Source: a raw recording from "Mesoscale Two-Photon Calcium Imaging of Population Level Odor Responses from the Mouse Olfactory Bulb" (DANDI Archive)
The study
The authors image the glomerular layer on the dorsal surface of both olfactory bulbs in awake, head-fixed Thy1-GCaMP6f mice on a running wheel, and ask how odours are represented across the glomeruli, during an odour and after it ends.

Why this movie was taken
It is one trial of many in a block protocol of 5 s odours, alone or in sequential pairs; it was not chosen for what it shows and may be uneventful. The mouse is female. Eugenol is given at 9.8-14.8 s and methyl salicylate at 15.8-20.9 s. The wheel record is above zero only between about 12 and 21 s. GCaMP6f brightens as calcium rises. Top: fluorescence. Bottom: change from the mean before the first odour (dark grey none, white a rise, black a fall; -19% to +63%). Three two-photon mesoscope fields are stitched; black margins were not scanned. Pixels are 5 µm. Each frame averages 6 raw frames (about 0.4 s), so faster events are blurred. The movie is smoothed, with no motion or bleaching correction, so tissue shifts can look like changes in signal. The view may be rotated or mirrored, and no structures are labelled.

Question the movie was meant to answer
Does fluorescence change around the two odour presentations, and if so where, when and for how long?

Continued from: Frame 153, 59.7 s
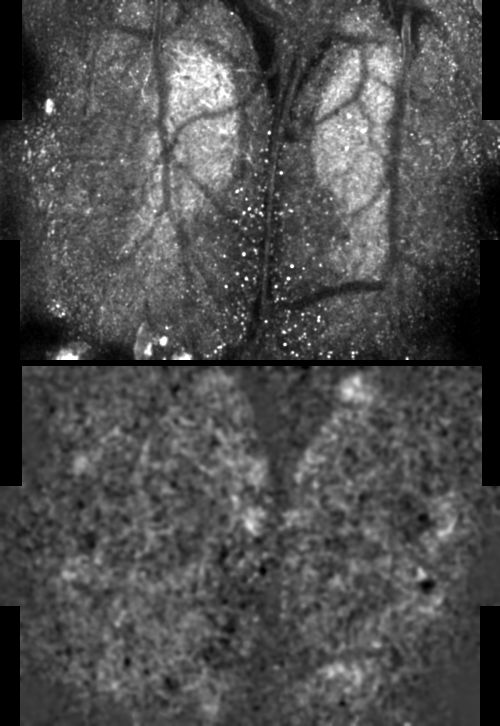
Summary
Sensory axons that share a receptor converge on one glomerulus, so an odour's identity is carried by which mitral and tufted cell tufts it excites; interneurons and receptor adaptation shape how long each stays active. Before odour, these output neurons already flickered, with a lateral cluster rising at 3.1 s and fading by 4.3 s. Eugenol recruited compact lateral tufts in both bulbs, one overlapping that cluster, and a pair flanking the midline from 10.2 s. More sites joined by 10.6 to 11.8 s. Nearly all dipped together at 14.1 s, rebounded at 14.5 s, and were mostly gone by 15.3 s, just after the odour. Methyl salicylate recruited a different lateral tuft and one near the midline by 16.5 s; the lateral tuft lasted to 21.2 s and was gone by 21.6 s. Several eugenol sites then relit at 21.6 to 22.8 s, and again at 51.1 s. Otherwise glomeruli and single cells fired in brief, scattered episodes until 59.7 s, some widespread (47.5 s). The tissue moved sideways by less than about 2 µm; a slight depth shift probably added to the changes at 14.5 to 16.9 s.

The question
Yes. Fluorescence rises at discrete glomerulus-sized sites soon after each odour begins, and each response lasts about as long as its 5 s odour. Eugenol's is bilateral, present from 10.2 to 14.5 s, halved by 14.9 s. Methyl salicylate's is sparser: mainly one lateral tuft from 16.5 to 21.2 s, with a second tuft near the midline that weakens and flickers. Neither leaves a sustained after-response. The relighting of eugenol sites at 21.6 s followed methyl salicylate's offset by under a second, but a similar pattern at 51.1 s had no odour, so one trial cannot make it an off-response. Running overlapped both odours, and the single trial prevents firm claims about inhibition.

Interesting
Within one odour, glomeruli kept different time courses: eugenol's main lateral tufts barely declined before 14 s, while its second lateral tuft and medial sites fell early. Dips shared by many sites (14.1, 18.9 s) recovered in one frame, so sniffing probably set them, whereas site-specific decline suggests adaptation or inhibition. I am fairly sure of the time courses, less of the causes. Recording breathing, with axon terminals imaged alongside, would separate these.

Eugenol's glomeruli became active together without eugenol (21.6 to 22.8, 51.1 s). Awake glomeruli have stable, glomerulus-specific background activity driven partly by airflow (PMC13116878), and sniffs deepen at odour offset (PMC3610170), so these may simply be excitable glomeruli; a trace of the recent odour is the alternative. I have moderate confidence in the recurrence and low confidence in its cause. Many trials, with and without eugenol, would test it.

Eugenol's sites were roughly mirrored, but methyl salicylate's two tufts had no clear partner. Another recording with the same vessel pattern, catalogued under a different mouse, shows the same two sites responding to methyl salicylate with little running, so the response is repeatable. The matching glomeruli may lie out of focus, or one nostril may receive more odour; volumetric imaging with airflow measured in each nostril would help.

